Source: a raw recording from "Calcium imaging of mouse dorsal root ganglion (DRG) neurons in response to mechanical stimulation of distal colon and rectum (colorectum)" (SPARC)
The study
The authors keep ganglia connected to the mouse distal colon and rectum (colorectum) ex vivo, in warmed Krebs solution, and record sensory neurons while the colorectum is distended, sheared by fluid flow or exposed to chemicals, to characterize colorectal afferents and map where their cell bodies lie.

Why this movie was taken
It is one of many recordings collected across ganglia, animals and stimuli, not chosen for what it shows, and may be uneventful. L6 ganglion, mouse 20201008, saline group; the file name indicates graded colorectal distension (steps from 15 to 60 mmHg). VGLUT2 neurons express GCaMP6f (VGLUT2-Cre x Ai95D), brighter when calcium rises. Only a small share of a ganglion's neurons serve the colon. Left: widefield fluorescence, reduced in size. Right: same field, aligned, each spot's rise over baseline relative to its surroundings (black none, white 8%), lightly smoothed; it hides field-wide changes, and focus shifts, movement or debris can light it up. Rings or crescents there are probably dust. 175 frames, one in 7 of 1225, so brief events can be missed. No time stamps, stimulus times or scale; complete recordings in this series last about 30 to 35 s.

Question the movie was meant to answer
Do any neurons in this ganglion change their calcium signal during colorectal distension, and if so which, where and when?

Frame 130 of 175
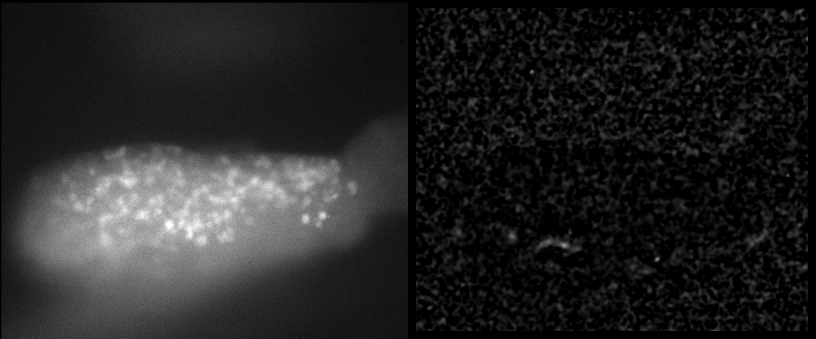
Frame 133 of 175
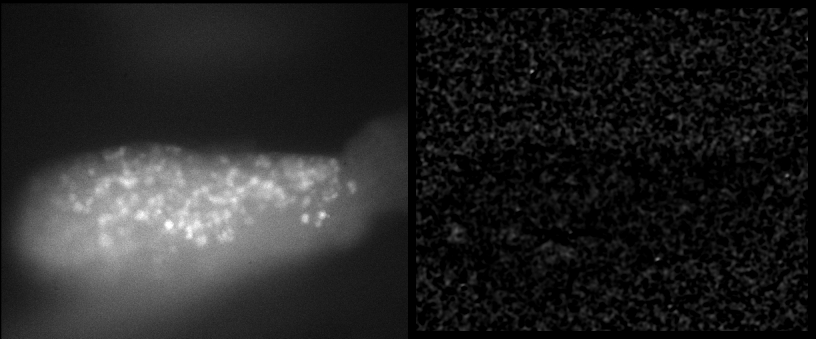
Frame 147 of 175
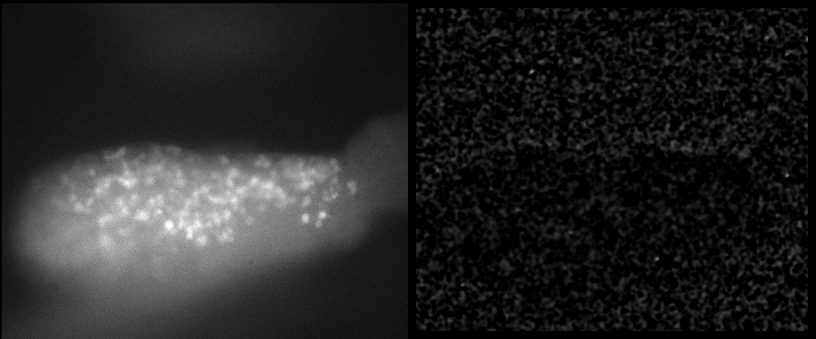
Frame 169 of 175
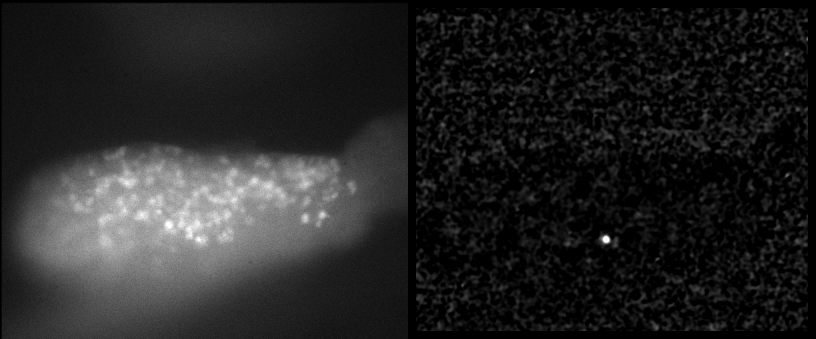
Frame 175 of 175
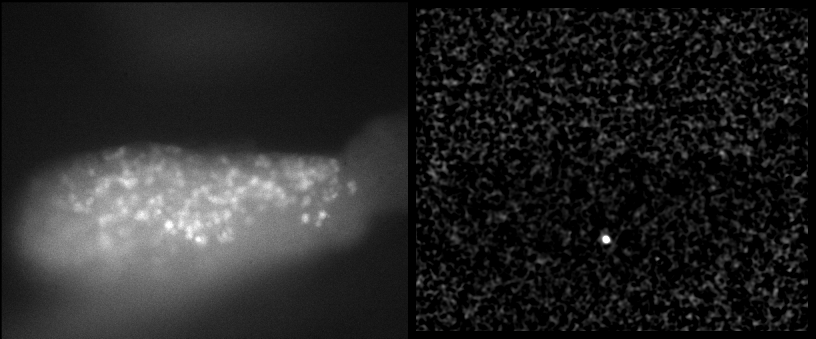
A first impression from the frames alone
A long calcium ramp starts only after the last probable distension has ended. Seen: the soma is dim at frame 160, strong at 165, at the map's ceiling by 169, and still high at 175. It shows no clearing phase, while the other two active cells are silent and the ganglion is still. The rise lasts about 3 s, unlike the sub-second rises and decays of the mid-band cell. Inference: sustained or accelerating firing, perhaps a delayed after-discharge following the strongest step, spontaneous firing, or input from another organ. Calcium overload in an injured cell would also give a ramp that does not clear. The recording ends before these can be separated.

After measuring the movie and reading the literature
One silent cell lights up after distension ends
In one of three recordings of a mouse sensory ganglion, one nerve cell with no clear response to four inflations of the colon began a steady calcium rise about five seconds after the last one ended; the rise is real, but whether it is chance firing or a late effect of the inflation could not be tested.

In one of three recordings of this L6 ganglion, one small cell at the lower edge of the soma band shows no clear response to four colorectal distensions and then brightens until the file ends. What made it do so could not be tested: there is no full-rate trace, no recording of this cell without distension, almost no pre-stimulus baseline and no later footage.

The rise itself is real. In the unprocessed fluorescence the cell is flat to about 0.4%, leaves baseline near frame 154 and reaches 17-18.6% at frame 175. Nothing else in the ganglion changes by more than 1.1%, and the rest of the adjacent larger soma stays flat. Registration residuals are below a third of a pixel. Keeping one frame in seven and reducing image size cannot produce this, though they can hide spike steps.

The deposited stack had already been aligned, and its empty border records how the ganglion moved. Together with a small alignment step for the first distension, it places the steps at about frames 7-31, 41-64, 73-97 and 106-129. With 5 s steps the ramp starts about 5 s after the last one and lasts at least 4.3 s. One spike gives a transient of about 1.3 s, so repeated firing or another sustained calcium entry is needed. The slope was falling by the end.

Each of the three recordings has one cell active after the last step, a different one each time. I first took this as evidence for ongoing firing. It is ambiguous: the other two cells also rise during distension in their runs, and in Lyr1 the mid-band cell follows the tissue movement closely. All three late events follow the strongest step, which an after-effect predicts too. Against an after-effect, the target did not clearly respond to any step, and it did not repeat in either other run, although focus differs and that test is weak. Movement-like changes of 2-5% at its position in those runs prevent a firm claim of silence there. The ganglion stayed displaced after the last step and relaxed slightly from frame 161, after the calcium rise had begun.

I put ongoing firing at about 45%, a delayed effect at 33%, and share the rest between other inputs, injury and artefact. The source text does not report such activity; its figures could not be viewed. The nearest paper opened reports spontaneous activity in 7.9% of control DRG neurons in vivo. What remains new is a single example in this preparation, so interest is low.

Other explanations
1) Delayed after-effect of the 60 mmHg step (after-discharge, gut relaxation or contraction), about 33%. For: 3 of 3 recordings have a cell active after step 4; the ganglion stays displaced after it; the Krebs recipe in the 2021 paper lists no nifedipine while the 2019 one does. Against: the target did not clearly respond to any of 4 steps, there is a silent gap of about 5 s, it did not repeat in 2 of 2 other runs (weak), tissue relaxation began after the calcium rise, and whole-nerve colon discharge is reported to return to baseline after phasic distension (another nerve).
2) Input from another organ or a cut branch, about 9%. Only 68 of 2060 VGLUT2-lineage lumbosacral neurons were traced from colon. Neither supported nor excluded.
3) Calcium overload in an injured or photodamaged cell, about 10%. For: no clearing phase in the file. Against: the slope is already falling and small increments are suggested. Neither is decisive.
4) Motion, focus, dust, alignment or processing artefact, about 3%. Against: neighbours flat, soma-shaped, 13.4% against a field sd of 0.29%. For: a small tissue relaxation from frame 161 overlaps the later part of the ramp.

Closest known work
Nearest: PMC11017743 (passages opened): spontaneous activity of single DRG neurons by GCaMP6s, 7.9% of neurons in saline controls. Same kind of event; differs in being in vivo, L4, somatic.
PMC6513768 (opened): same laboratory, mouse cross, L6 and 5 s steps, with calcium transients matched to action potentials; no word hit for spontaneous or delayed activity; bath had nifedipine.
PMC7991386 (opened): source paper, as above.
PMC6971316 (passages): ex vivo colon splanchnic nerve has baseline discharge and returns to it after phasic distension; multi-unit, other nerve.
PMC3791392 (passages): ongoing calcium transients in mouse colon afferent endings under maintained stretch; endings, not somata.
PMC9543404 (passages): colon preparation with muscle blocked; bears only on the motility rival.
PMC6288476: opened, no match. PMC3025511: not in the collection.
Left as new: only one example with its timing in an ex vivo L6 ganglion attached to colon; no new mechanism.

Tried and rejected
Motion or focus as the cause: rejected. Lyr1, Lyr2 and Lyr3 as simultaneous planes of one run: rejected, the shared mid-band cell has different traces in Lyr1 and Lyr2. Same-cell ramp in Lyr1 and Lyr3: none found. This is weak: the measure sees the mid-band cell in Lyr1 and the upper-left cell in Lyr3, but out of focus in Lyr3 the mid-band cell gives only 4.6%, no clearer than edge and focus noise.
Measured against me: at the target's position Lyr1 shows about 2-3% in step 4, and Lyr3 about 3-5% in gaps before steps 3 and 4. Both follow tissue movement, and neighbouring edges do the same, but a weak response cannot be excluded, so 'silent' holds only at about the 2% level in the main movie. I first counted Lyr1's late mid-band onset in step 1 as evidence of stimulus-independent firing; it follows that run's tissue movement, so I withdrew it.
Tissue relaxation as trigger: begins at about 161, after the ramp. Event screening in other movies returned mostly movement signals and was not used as a count. Full-rate trace: not available.

